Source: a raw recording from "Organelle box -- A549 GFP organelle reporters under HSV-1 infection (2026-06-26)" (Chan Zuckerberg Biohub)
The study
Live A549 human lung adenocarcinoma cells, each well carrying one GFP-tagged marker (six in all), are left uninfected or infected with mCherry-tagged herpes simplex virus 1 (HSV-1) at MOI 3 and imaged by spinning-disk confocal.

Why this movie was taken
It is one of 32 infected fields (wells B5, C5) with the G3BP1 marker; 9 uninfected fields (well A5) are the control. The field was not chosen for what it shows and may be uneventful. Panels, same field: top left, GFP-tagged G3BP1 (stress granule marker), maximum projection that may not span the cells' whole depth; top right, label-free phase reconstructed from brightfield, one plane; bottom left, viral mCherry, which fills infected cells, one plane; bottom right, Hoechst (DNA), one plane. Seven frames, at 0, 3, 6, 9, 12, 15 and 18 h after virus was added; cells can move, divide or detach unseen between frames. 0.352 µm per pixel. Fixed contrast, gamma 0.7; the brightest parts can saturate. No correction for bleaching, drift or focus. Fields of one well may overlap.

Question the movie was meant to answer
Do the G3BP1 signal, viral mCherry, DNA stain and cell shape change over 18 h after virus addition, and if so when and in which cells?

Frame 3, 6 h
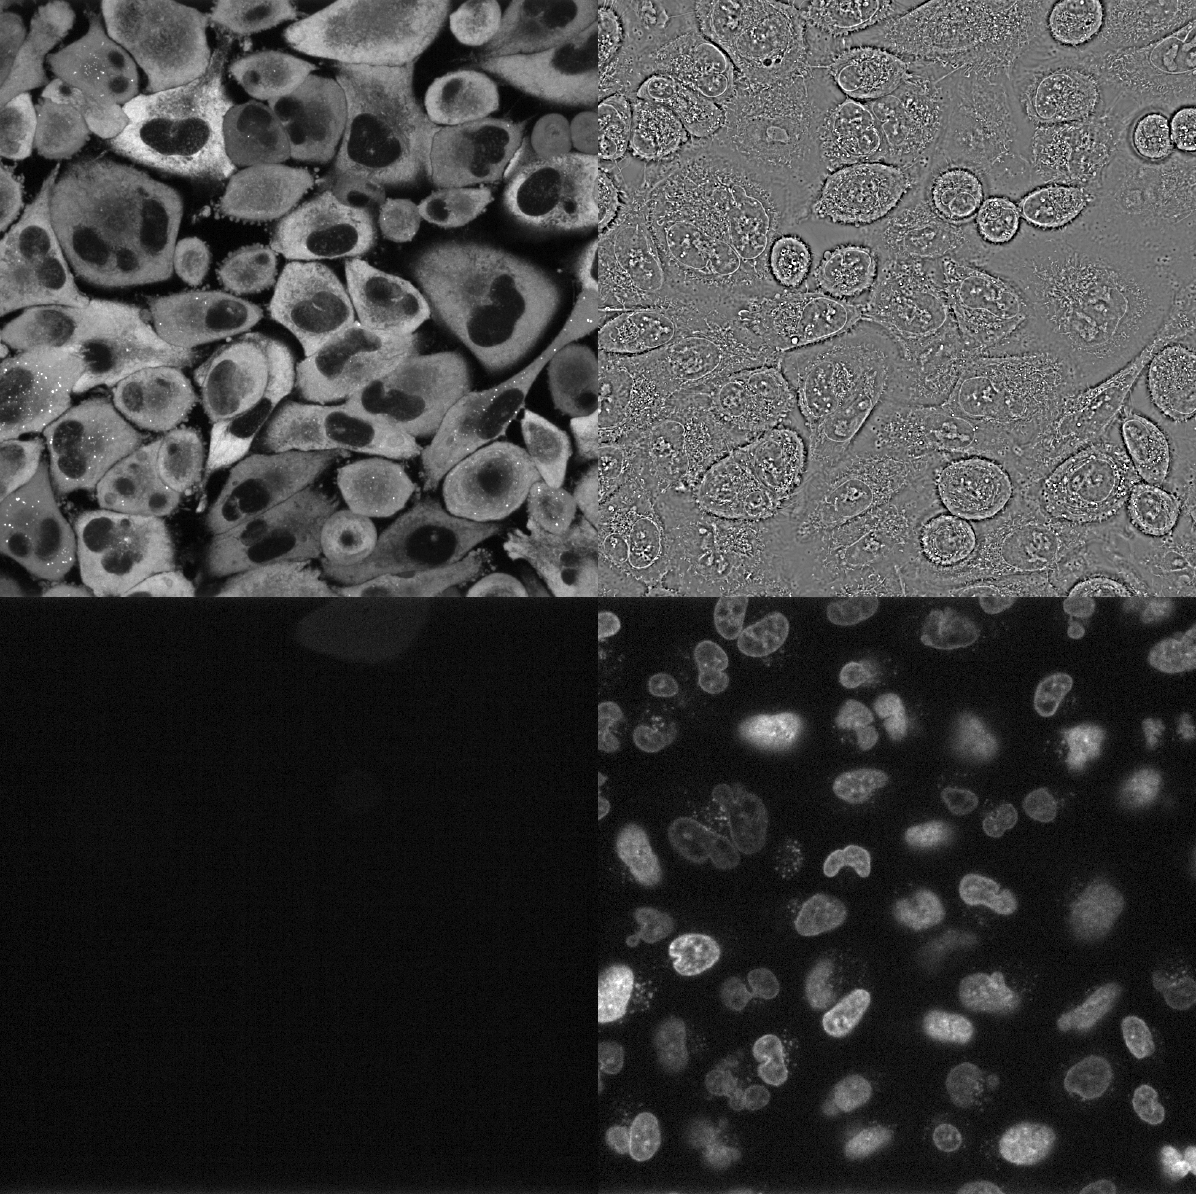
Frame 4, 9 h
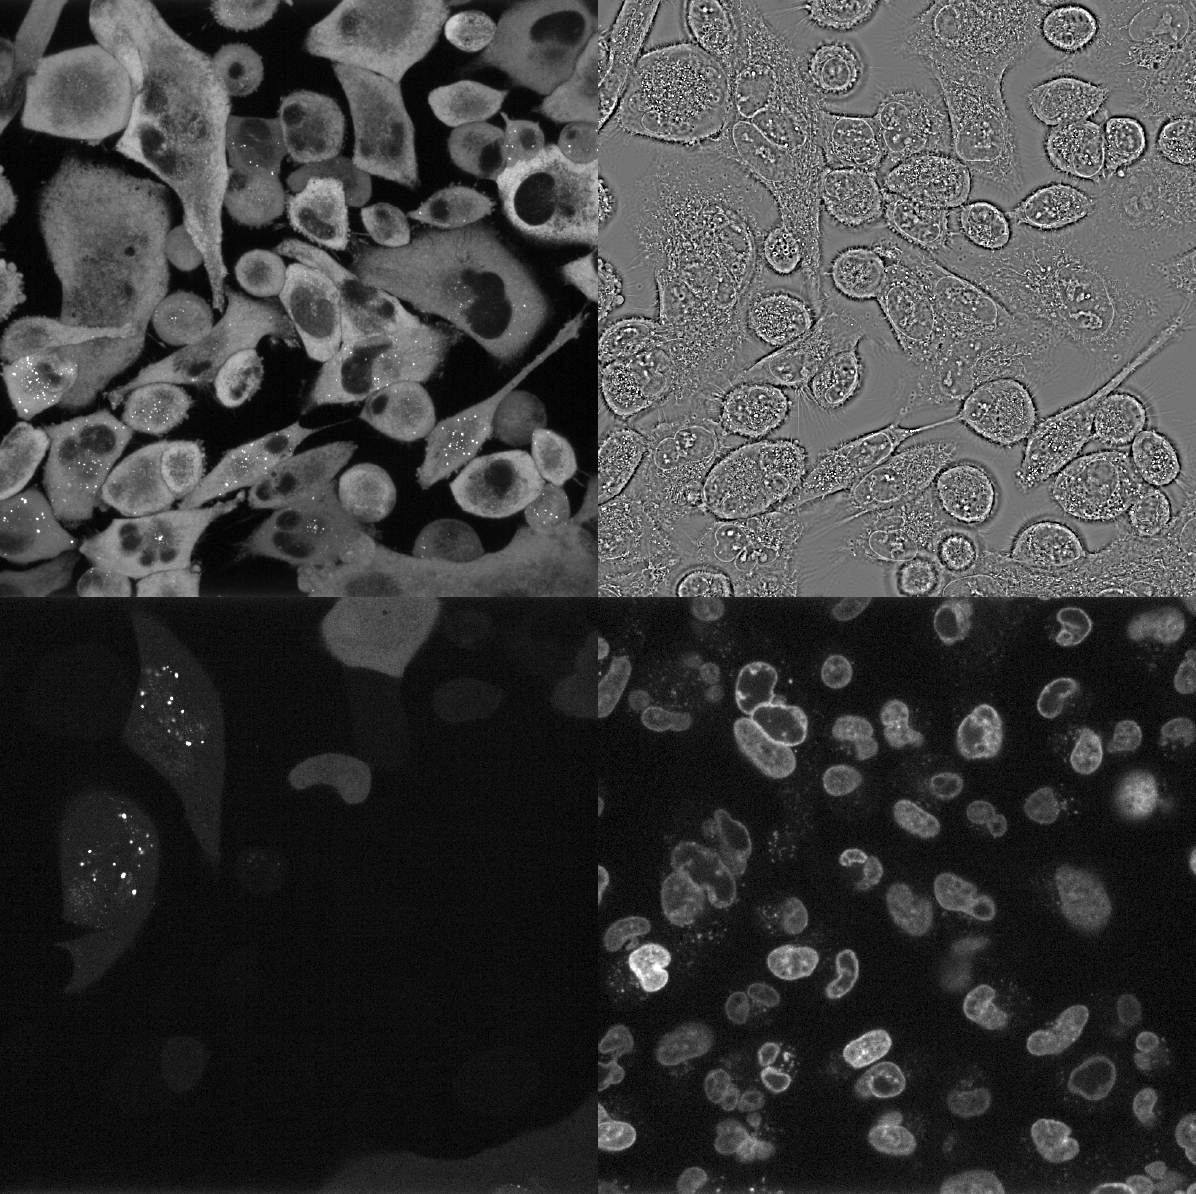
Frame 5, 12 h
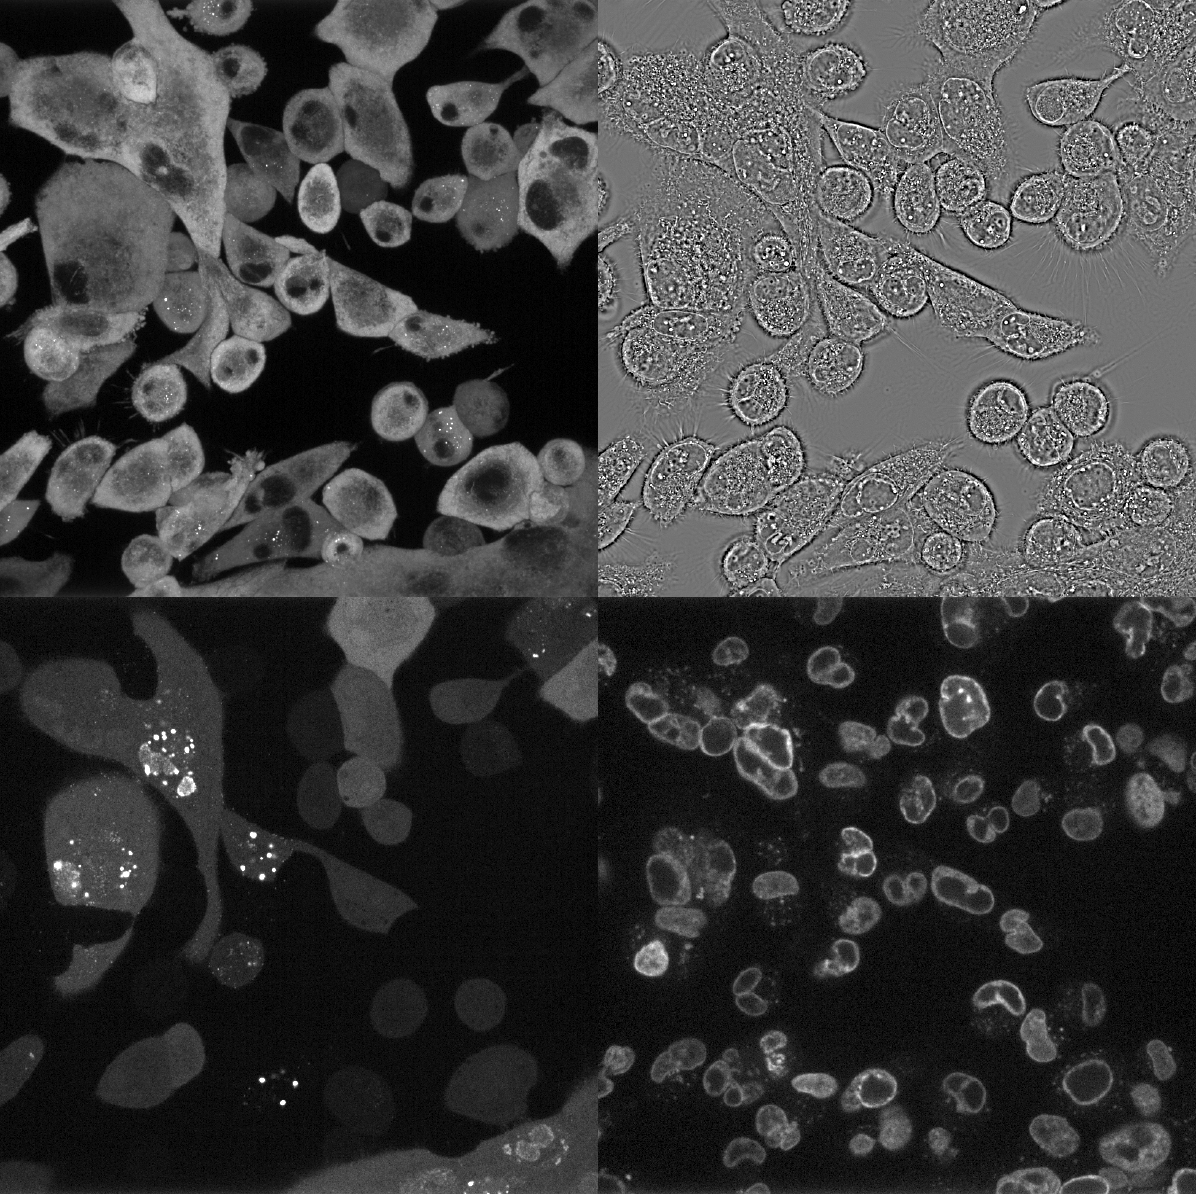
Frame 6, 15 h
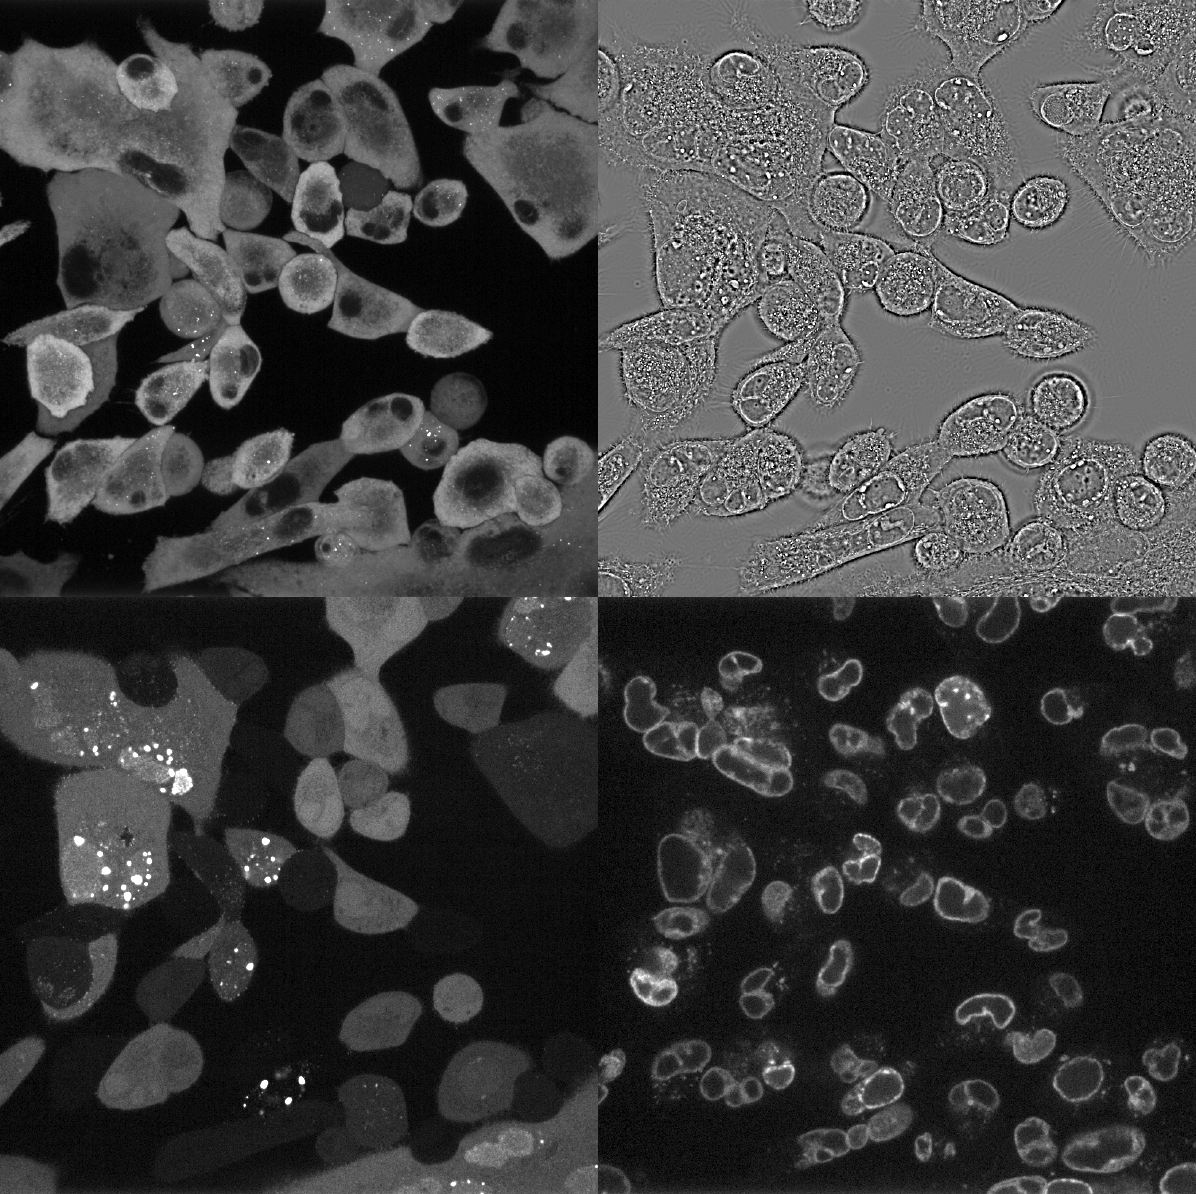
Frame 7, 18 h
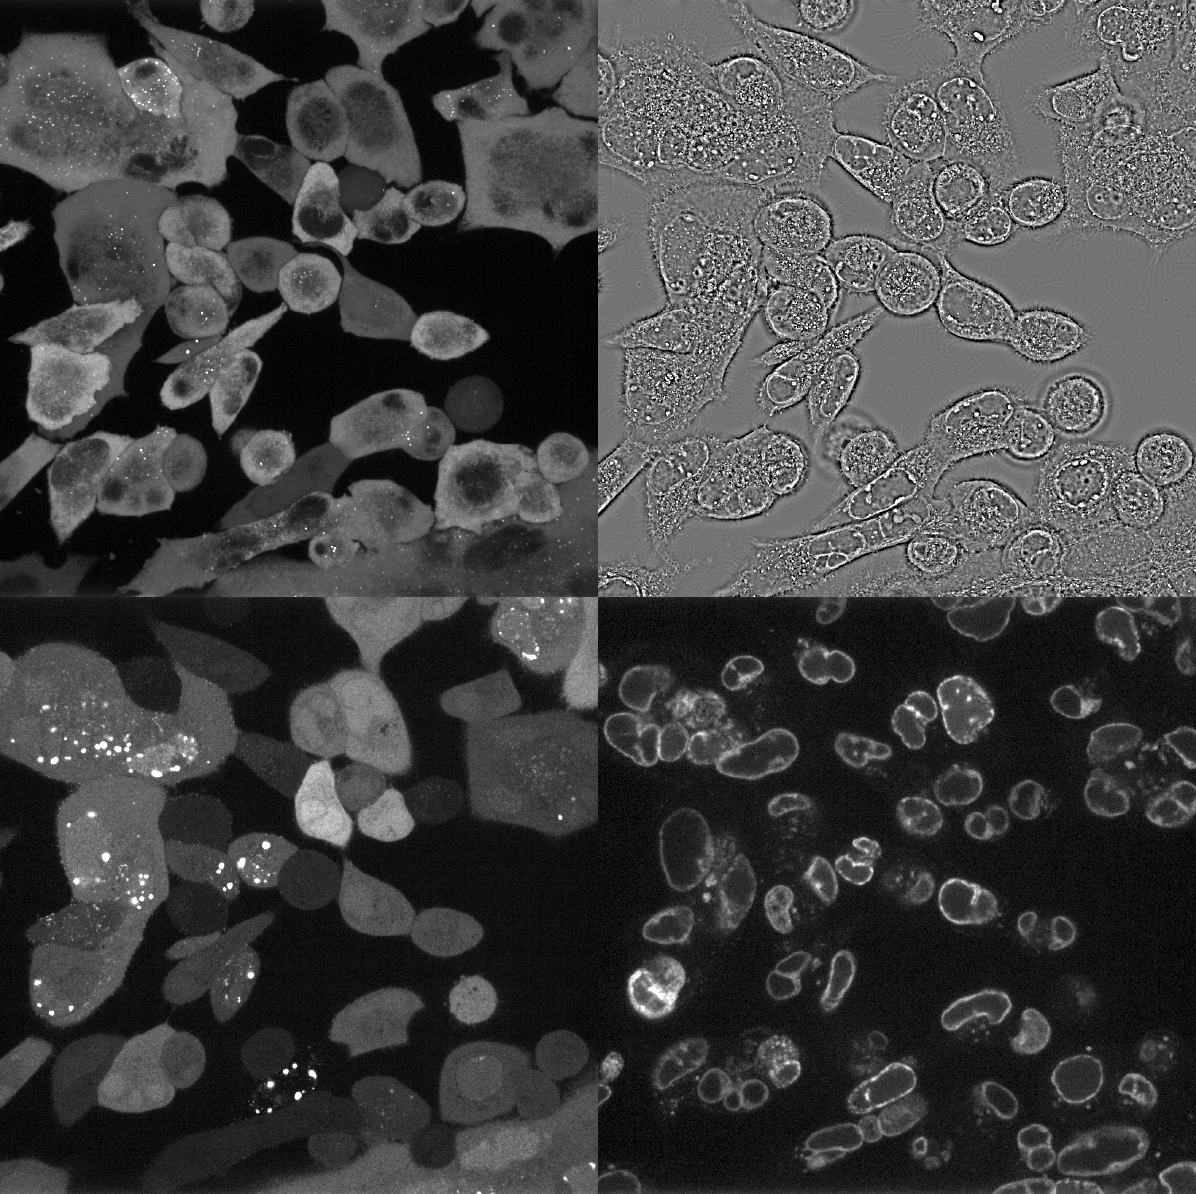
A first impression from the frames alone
Bright viral-mCherry dots form in some cells regardless of their diffuse mCherry level. Seen: discrete mCherry dots are absent at 6 h, appear at 9 h in two large multinucleate cells, and become brighter and more clustered near or over nuclei by 12-18 h. The strongest diffuse expressers near the centre at 18 h show few or none, while one cell has dots around a hollow nucleus with almost no diffuse signal. Dots and diffuse signal therefore do not simply scale together. Inference: possibilities are viral protein assemblies at nuclei, reporter aggregates, or acid-resistant mCherry accumulating in lysosomes after autophagy. In the low-diffuse cell, uptake of mCherry-bearing debris or virus is also possible. The background says mCherry fills cells and does not predict dots.

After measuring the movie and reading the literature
Red viral protein clumps, mostly in infected nuclei
From about 9 hours after herpes virus was added, bright red clumps appear in some cells, mostly within the nucleus outline (most dots nuclear in 67 of 88 dotted nuclei at 18 hours), and resemble known clumps of tagged virus-shell protein, although what they are made of was not tested.

Two limits come first. No test here identifies the protein: the construct is undisclosed and there is no capsid stain. And the headline that dots form 'regardless' of diffuse mCherry is not supported across cells.

HSV-1 assembles capsids in the nucleus while host chromatin is displaced to its edge. In this field viral mCherry also forms bright dots in some cells: 0 at 6 h, 25 at 9 h and 113 at 18 h. Over four infected fields, 103 of 267 mCherry-positive nuclei carried a very bright dot at 18 h. Two uninfected fields gave 0-1 detections per frame. Fine specks were already visible at 6 h in one C5_8 cell.

Most bright dots lie within the nuclear outline: a nuclear majority in 37 of 44 dotted nuclei at 12 h and 67 of 88 at 18 h. This exceeds local chance in B5_6 and C5_8 at 12-18 h and in C5_15 at 15-18 h, but never significantly in B5_13. That makes lysosomes a poor main explanation, though one mCherry plane cannot exclude vesicles in folds. In one low-diffuse cell the nucleus was hollow at 9 h, before any dot; 4, 7 and 8 bright dots followed, along the inside of its chromatin ring. Uptake of debris is unlikely there.

Dots and diffuse signal relate weakly. An absolute threshold, unbiased for bright synthetic dots, gives rho 0.35-0.44 at 18 h. A relative threshold gives 0.05, but thresholds of that type miss most dots in the brightest cells. Two cells show the mismatch by eye: the low-diffuse one, and a bright C5_15 cell still smooth at 12 h.

Other evidence is mixed. Dots meet phase-bright bodies in B5_6 at one offset, but matched tests pass in only 7 of 12 field-times at best. Dotted nuclei are not consistently more hollow.

Display and sampling: the mCherry panel is a single plane, not a projection, so projection cannot create the dots; reduced size, gamma and saturation affect apparent size and brightness. Only GFP is projected. The 3 h excerpting blurs onset.

Inference, about 60%: nuclear aggregates of a tagged capsid protein, as described for FP-VP26 viruses in PMC3432071. Against it, many cells fill smoothly with mCherry, as the record says; soluble fusion protein or mixed stock could explain this. Nuclear quality-control foci are the chief rival. What remains new is only the occurrence in live A549 cells with this reporter. Practically, total mCherry in this archive mixes diffuse and clumped signal.

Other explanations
1. Free or otherwise tagged mCherry in virus-induced nuclear quality-control foci (VICE-like), about 18%. For: nuclear, diffuse fill. Against: VICE domains form within about 2 h, bright dots here from 9 h; mCherry is not expected to misfold (knowledge).
2. Acid-resistant mCherry in lysosomes or autophagosomes, about 7% as main source. Against: most bright dots inside the Hoechst outline. One-plane mCherry cannot exclude vesicles in nuclear folds or just above/below, and 21 of 88 dotted nuclei at 18 h lack a nuclear majority.
3. Uptake of debris or virus by the low-diffuse cell, about 5%. Against: nucleus already hollow at 9 h, before dots; dots along the inside of its chromatin ring (1 cell).
4. Bleed-through, autofluorescence, hot pixels, under 2%. GFP at dots near null; uninfected fields 0-1 dots per frame.
5. Detector bias or focal plane producing the dot/diffuse mismatch: likely contributes at 18 h. It does not easily explain the two named cells at 12 h, though a single plane may miss dots in the bright one.
6. Mixed stock (tagged, reverted, truncated or recombined reporter) explaining smooth versus dotted cells, about 30%, compatible with the main explanation.

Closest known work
Nearest: PMC3432071 (opened): HSV-1 GFP/mRFP-VP26 nuclear aggregates in a subset of cells, increasing over hours, depending on tag and cell line; wild type also late. Same: nuclear clumps, timing, heterogeneity. Differs: fixed Vero, plus HeLa, RPE, neurons; tag known, composition stained. Left as new here: only that similar dots appear live in A549 with this archive's undisclosed reporter, and their weak relation to diffuse signal.
PMC4664988 (passages opened): review; assemblons as dead-end capsid-protein aggregates; recombination and mixed populations.
PMC8673650 (passages opened): live VP26-mCherry plus Hoechst, spinning disk, marginated chromatin at 4-12 h; single capsids tracked in Vero, not aggregates.
PMC5977239 (passages opened): reports aggregates and reversion for earlier FP-VP26 HSV-1; HSV-2 mNeonGreen fusion lacks them.
PMC2991270 (passages opened): VICE domains, the rival.
PMC6832731, PMC5378911 (not opened): chromatin margination.

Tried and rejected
Permissive detector's location test near area null at 15-18 h in B5_6 and C5_8; replaced by a contrast threshold with local null, then per-nucleus counts because dots in one cell are not independent. Dots and diffuse signal unrelated at 18 h: withdrawn, detector bias. Dots always phase-dense: withdrawn, mixed. Dots tied to hollow nuclei: not consistent. Inner-rim enrichment as a rule: not established. Restriction to giant cells: rejected. Dots as G3BP1 granules: rejected. Individual dots were not tracked between 3 h frames.

